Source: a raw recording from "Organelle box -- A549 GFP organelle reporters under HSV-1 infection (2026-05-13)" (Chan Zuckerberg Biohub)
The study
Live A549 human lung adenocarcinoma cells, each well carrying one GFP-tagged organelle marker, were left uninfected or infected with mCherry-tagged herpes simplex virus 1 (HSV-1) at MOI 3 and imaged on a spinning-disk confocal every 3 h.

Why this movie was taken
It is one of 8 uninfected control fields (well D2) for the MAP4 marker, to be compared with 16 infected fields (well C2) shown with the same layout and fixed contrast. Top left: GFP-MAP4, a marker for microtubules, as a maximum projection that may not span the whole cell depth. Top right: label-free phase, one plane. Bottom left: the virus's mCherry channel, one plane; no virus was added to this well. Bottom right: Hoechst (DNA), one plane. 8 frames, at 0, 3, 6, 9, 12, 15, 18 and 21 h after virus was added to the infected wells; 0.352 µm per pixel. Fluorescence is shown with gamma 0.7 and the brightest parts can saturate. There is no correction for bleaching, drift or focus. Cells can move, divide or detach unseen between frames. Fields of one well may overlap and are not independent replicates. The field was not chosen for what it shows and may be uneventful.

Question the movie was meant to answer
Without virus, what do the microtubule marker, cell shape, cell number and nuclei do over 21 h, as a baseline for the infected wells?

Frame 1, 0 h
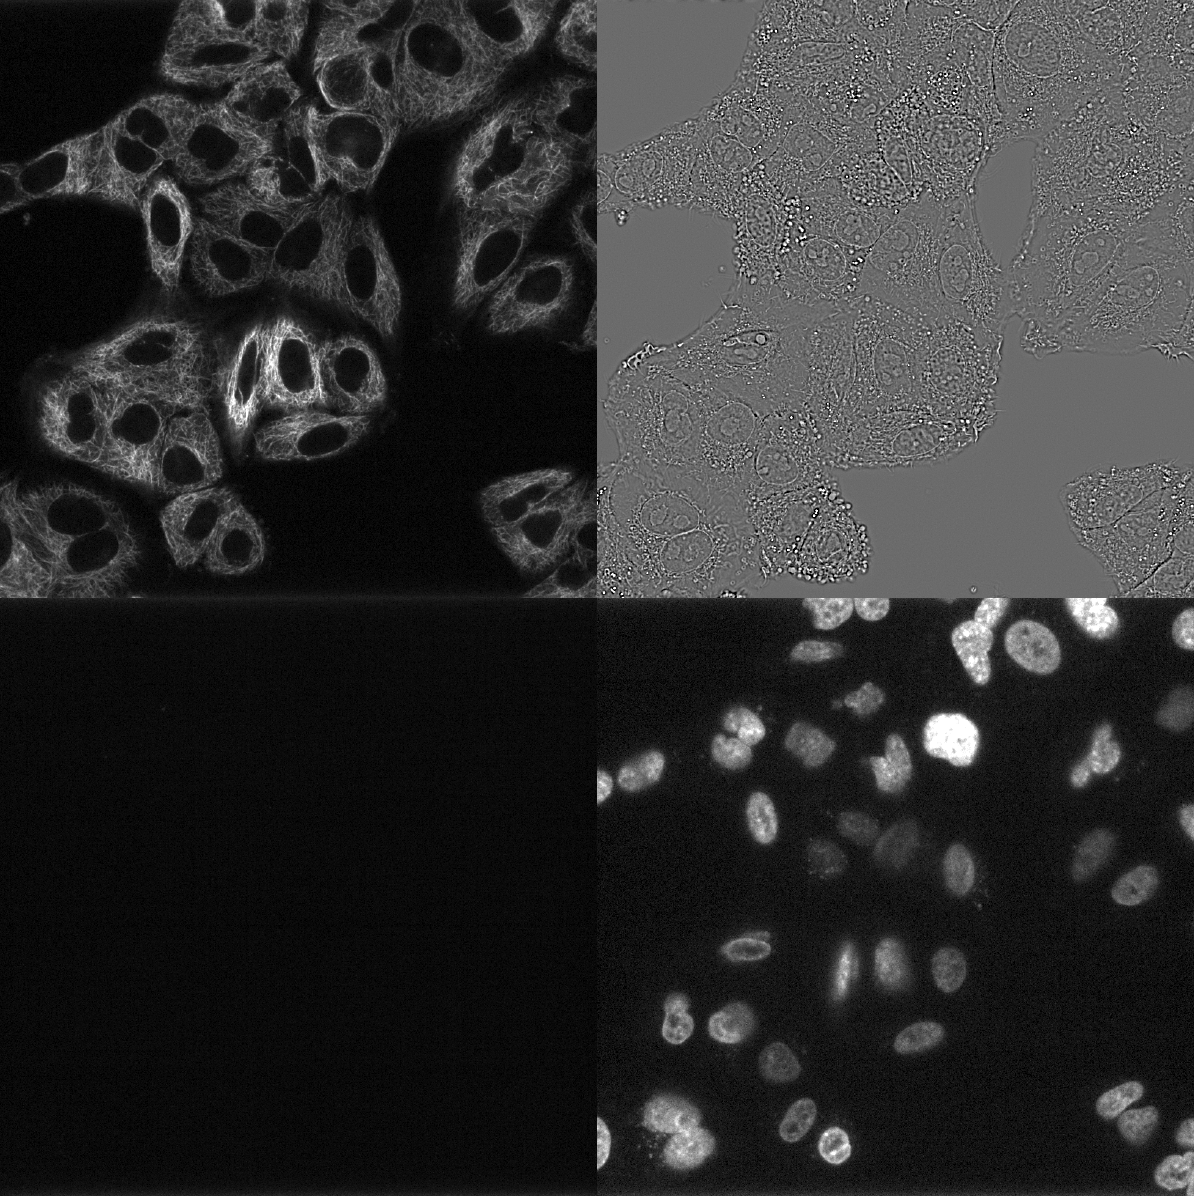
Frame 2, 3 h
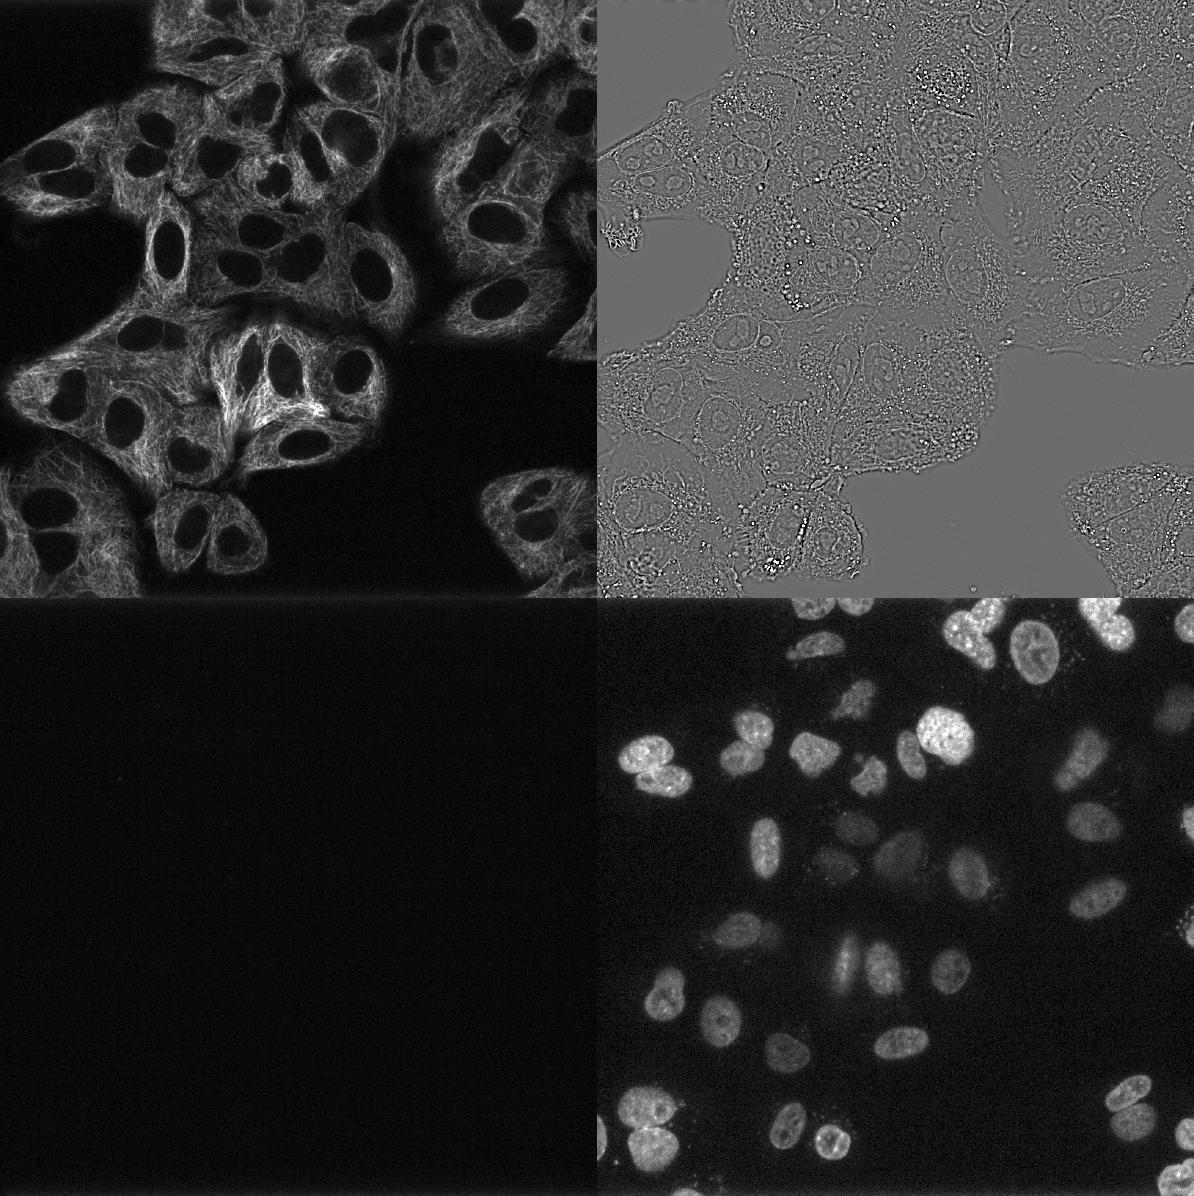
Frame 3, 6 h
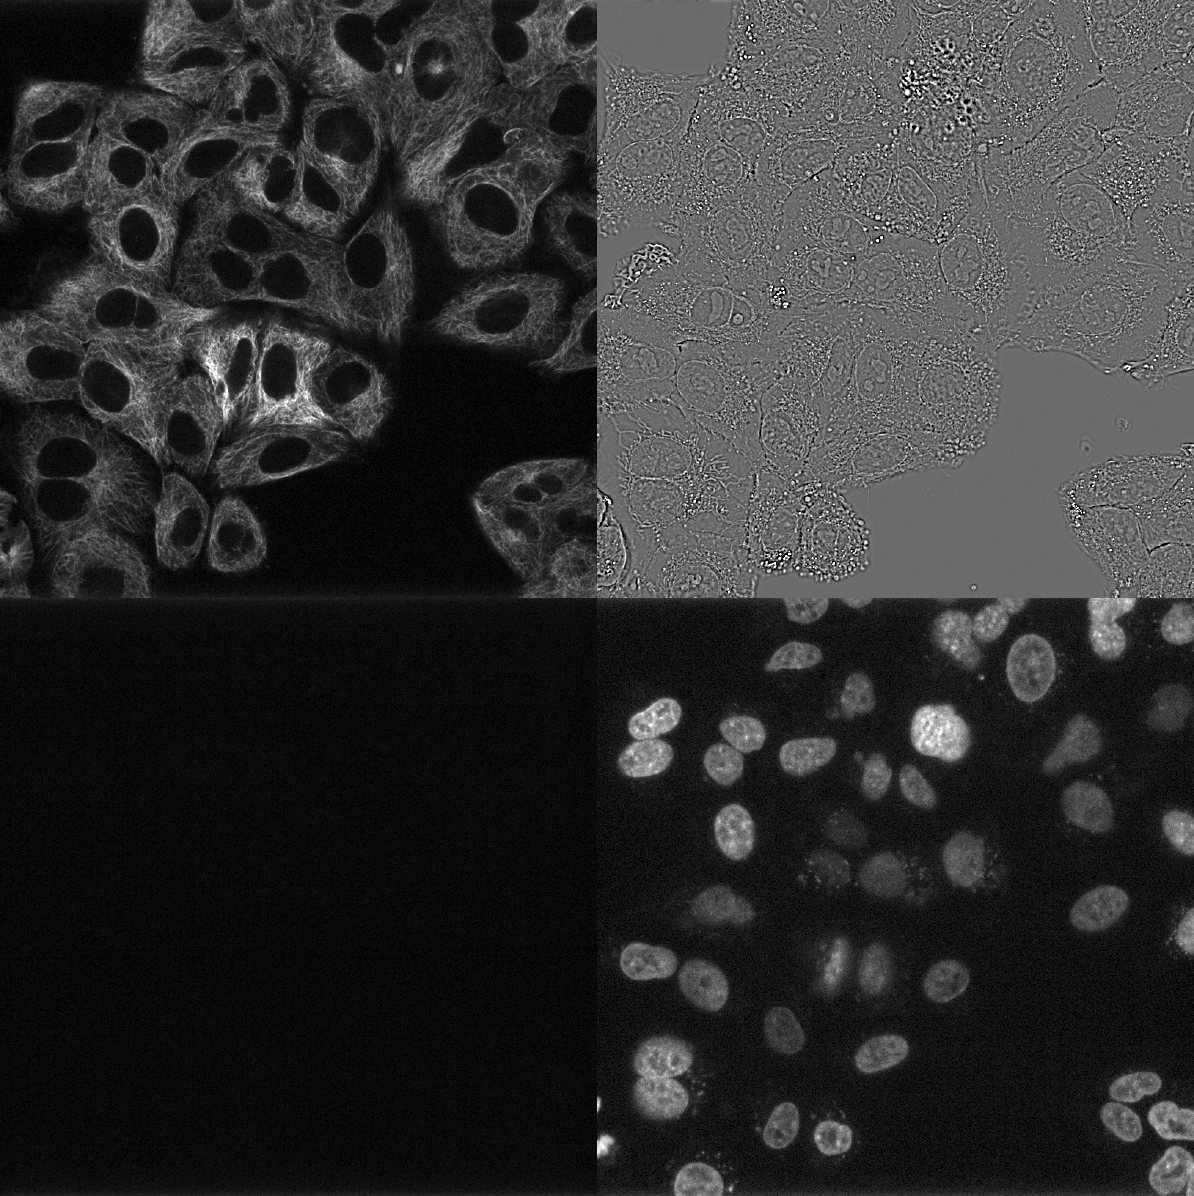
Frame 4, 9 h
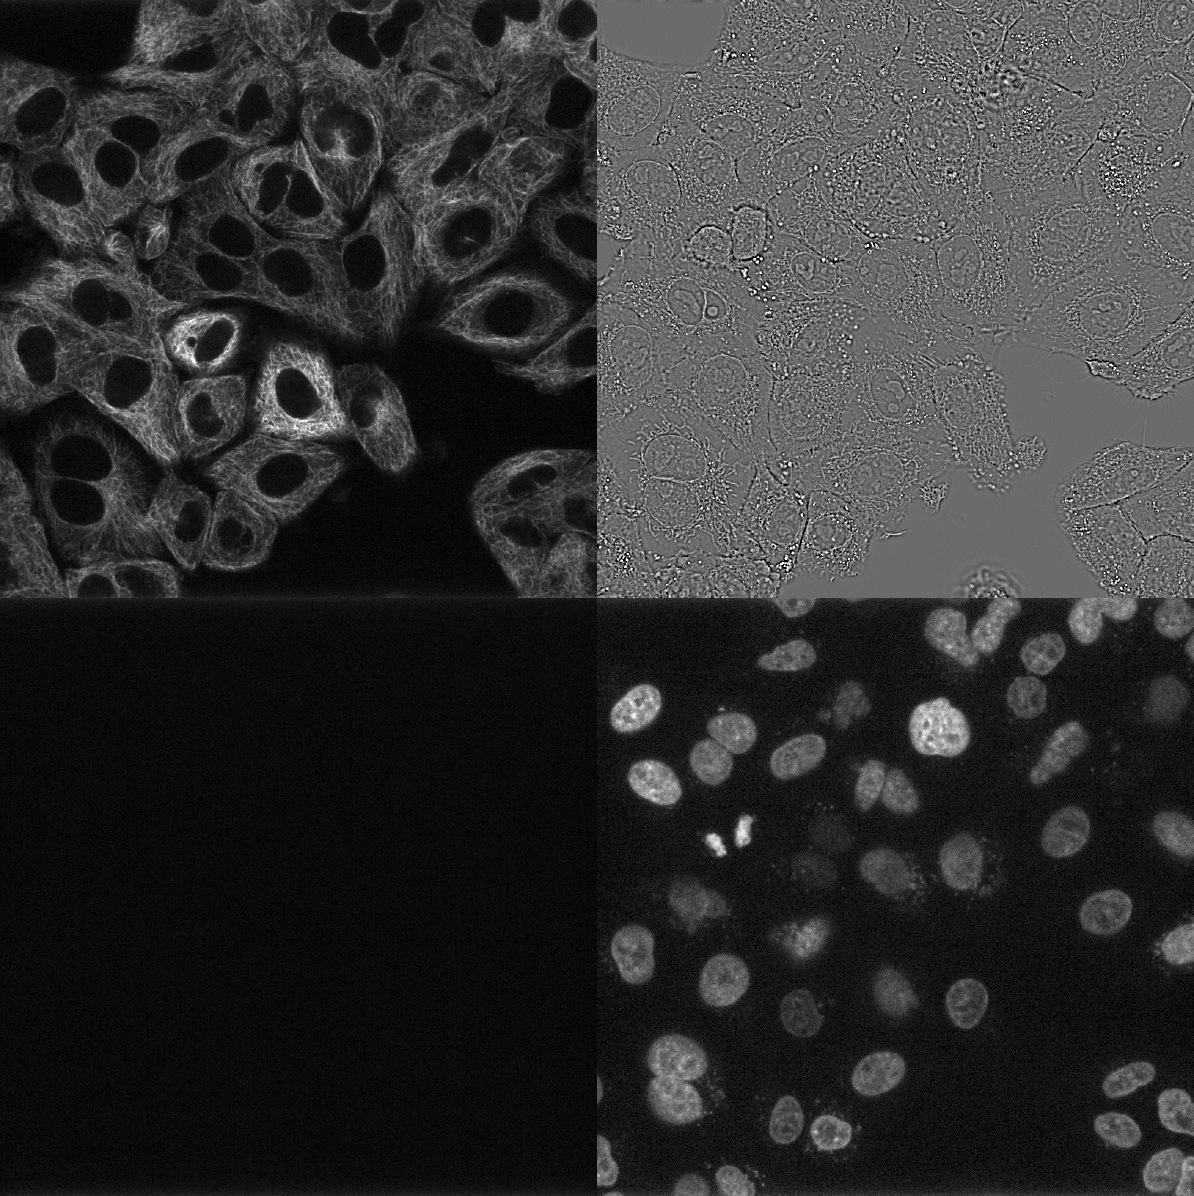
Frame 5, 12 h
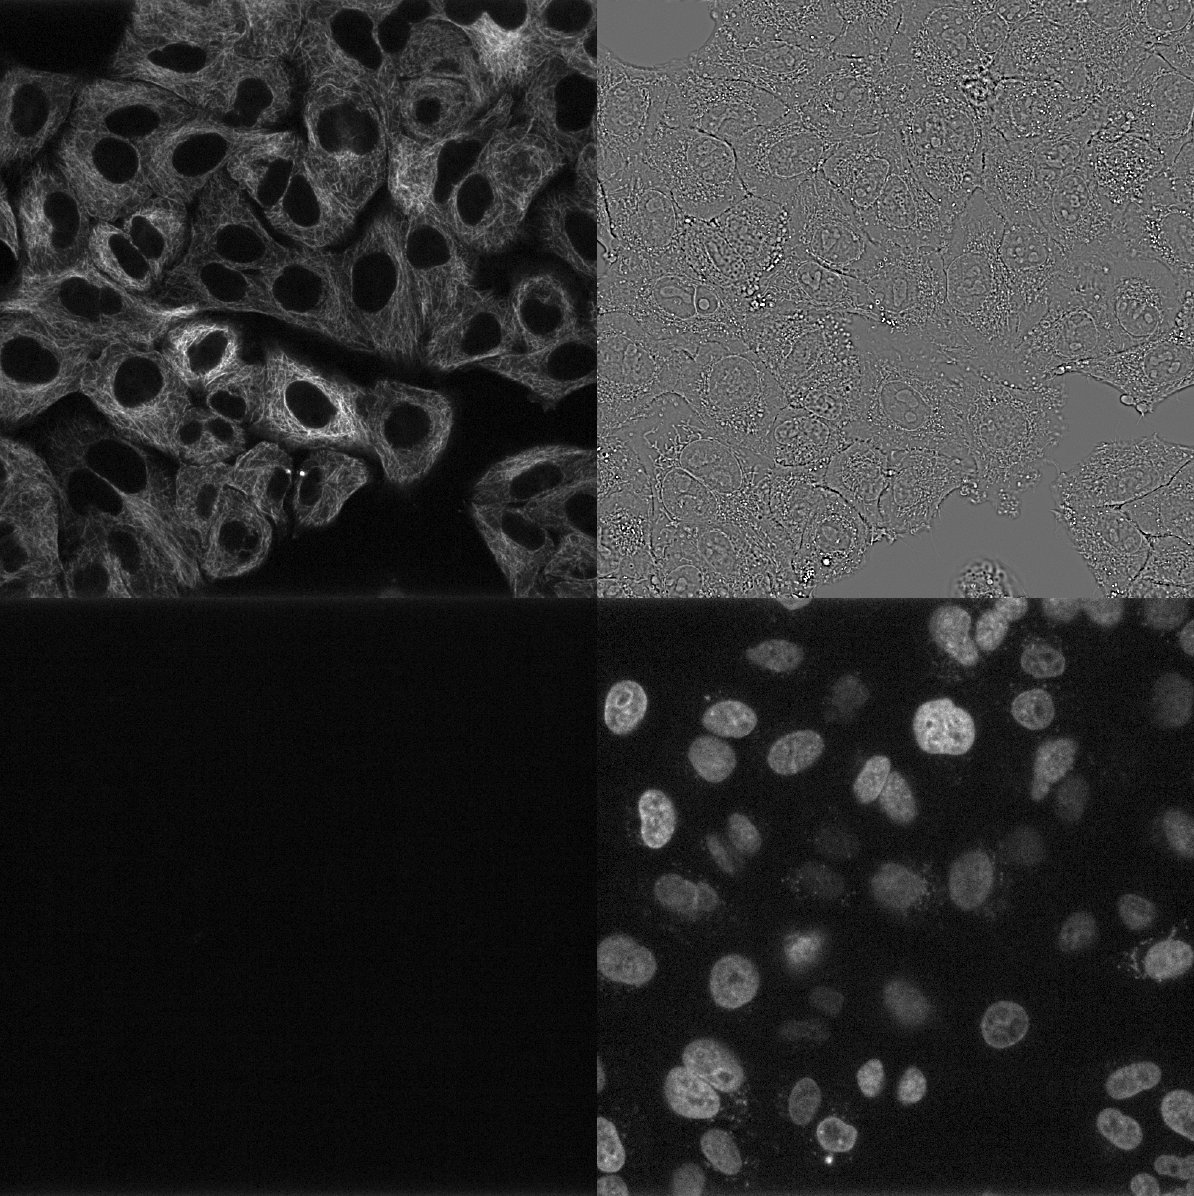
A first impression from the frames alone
A probably binucleate cell condenses into three chromatin masses, then returns to interphase with several nuclei and small satellites. Frames show two large touching nuclei from early on, with sharp rims at 15 h. At 18 h there are three very bright separate chromatin masses and a MAP4 tuft beside them, with a blebbing, retracted outline in phase. At 21 h at least three smooth nuclei cluster around tiny Hoechst bodies. Recovery of smooth nuclei argues against apoptosis. Inference: the two genomes entered one multipolar mitosis, possibly with extra centrosomes, and stranded chromosomes formed micronuclei. That would be spontaneous genome instability in an uninfected control, and it could be misread as a viral effect in infected wells.

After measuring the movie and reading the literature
Two-nucleus cancer cell divides messily, then recovers
In an uninfected dish, one lung cancer cell that appears to have two nuclei packed its DNA into three separate clumps and, three hours later, its place held several smooth nuclei and a few tiny stray ones: an untidy division of a kind already filmed in this cell line.

What cannot be settled comes first: there is no membrane, centrosome or spindle-pole marker, one DNA plane, and 3 h between frames. This is one event.

A large cell, or close pair, at the lower left of this uninfected A549 field has two big nuclei touching from 0 to 15 h. They sit in one microtubule network and one ring of organelles, and the phase line between them ends about where the nuclei stop touching. I infer a binucleate cell. Touching nuclei alone would not show this: in D_2_2 a similar pair has a border running past the nuclei and divides into four ordinary nuclei, and another main-movie pair simply separates.

At 18 h three compact Hoechst masses lie 12 to 21 um apart, with the brightness of ordinary mitotic chromosomes. Phase shows a blebbing body with three lobes, one over each mass. A bright MAP4 tuft sits in the cup of the largest mass, like a late spindle pole, and a weaker one beside the smallest; the left mass has none, so a third pole is inferred. At 21 h the place holds three smooth nuclei, two micronuclei and a speck. A fourth bright nucleus appeared nearby, but adding it makes the Hoechst total 1.31 times that at 15 h, above the three usable control divisions (0.77 to 1.01); without it the ratio is 0.86. I therefore claim at least three. Recovery without debris argues strongly against apoptosis.

The reader's observation is confirmed. The interpretation is partly supported: an abnormal mitosis of one binucleate cell is about 75% likely, and a single multipolar figure about 55%. Two parallel bipolar divisions in one cytoplasm (20%) or two synchronous sibling cells (15%) remain possible. Extra centrosomes, aneuploidy and cause are untested. Hoechst and phase are not projections, so projection did not make the three masses, but a single plane could hide a fourth mass.

No three-mass division appeared in the 5 other movies opened, infected ones being viewed only coarsely. D_2_2 has two other irregular divisions with surviving lobed nuclei. No rate can be given.

No paper accompanies the record. The biology is known: A549 tracking, with control-siRNA cells, reports multipolar division after sibling fusion (PMC9560164); tripolar division of a binucleate bronchial cell has been filmed (PMC5355243); and daughters of multipolar divisions often re-merge (PMC13267767). The practical point is narrow: at least one multinucleate, micronucleated group in this control arose without virus, so such nuclei alone are not evidence of infection.

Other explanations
1. Two bipolar spindles in one cytoplasm, two of four masses merged or out of plane: about 20%. For: U-shaped largest mass, then a touching pair of nuclei. Against: three lobes; one MAP4 tuft in the cup of the U.
2. Two touching sibling cells dividing in synchrony: about 15%. For: this really happens in this well; the D_2_2 pair looked similar in Hoechst and gave four nuclei, and another touching pair in the main movie separated. So touching nuclei alone prove nothing. Against: the D_2_2 pair had a phase border running well past the nuclei; here the line stops about at the nuclear contact and microtubules and organelles enclose both. D_2_2 daughters were regular, without micronuclei.
3. Third mass from another cell: about 6%. A neighbour was mitotic at (208,505) at 15 h, but its pale presumed daughters are seen separately at 18 h, and the third mass lies in a lobe of the same body.
4. Apoptosis, with other nuclei moving in: about 4%. For: blebs at 18 h. Against: structured MAP4 tufts, no debris, recovered nuclei; a blebbing post-mitotic pair in D_2_2 survived.
5. Display or projection artefact: under 1%. Hoechst and phase are single planes, so projection did not make the three masses, and three channels agree. A single plane could hide a fourth mass or a bridge, change apparent sizes, or cut a lobed nucleus into pieces; MAP4 projection can overlay neighbours' microtubules.

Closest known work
Nearest: PMC9560164 (passages read; eLife 2022). Tracks A549, including scrambled-siRNA controls; categorises tripolar and tetrapolar divisions, and reports multipolar division after sibling fusion, rare in controls. Same line and sequence. Differs: the passages read describe no DNA or microtubule marker. Left as new: only the MAP4 plus Hoechst view of one case.
PMC5355243 (passages read): binucleate HBEC cell, tripolar mitosis, three daughters with differing chromosome 12:8 counts (Fig. 2A caption suggests just this). Differs: asbestos-treated study, FISH.
PMC13325660 (passages read): spontaneous multipolar mitosis, about 1-2% in MCF10A, 99.4% survival.
PMC3071733 (passages read): 2.37% of control HK2 divisions multipolar; treated-cell GFP-tubulin movies of tripolar division and re-merging daughters.
PMC13267767 (passage read): HCT116 after genome duplication; daughters of multipolar segregation often fuse into multinucleate cells.
PMC3208627 (passages read): most induced binucleate cancer cells tested enter mitosis whatever their p53 status.
PMC11287020 (passages read): multipolar or bipolar mitosis after genome doubling varies by line; no A549 passage returned.

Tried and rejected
Hoechst mass balance: run on controls; it came out against including the fourth nucleus (1.31 against 0.77-1.01), but with three usable controls and one plane it is weak. A first version merged touching nuclei and was discarded. Masses at 18 h (395:573:146) do not map onto nuclei at 21 h in proportion, so DNA shares are not claimed. Daughter-cell count at 21 h: no reliable borders; a MAP4 dot at (122,503) might be a midbody, unproven. Condensed-chromatin list also picks up bright interphase nuclei, so no mitotic rate is given. My earlier claims of "probably four" nuclei and 85% were lowered.

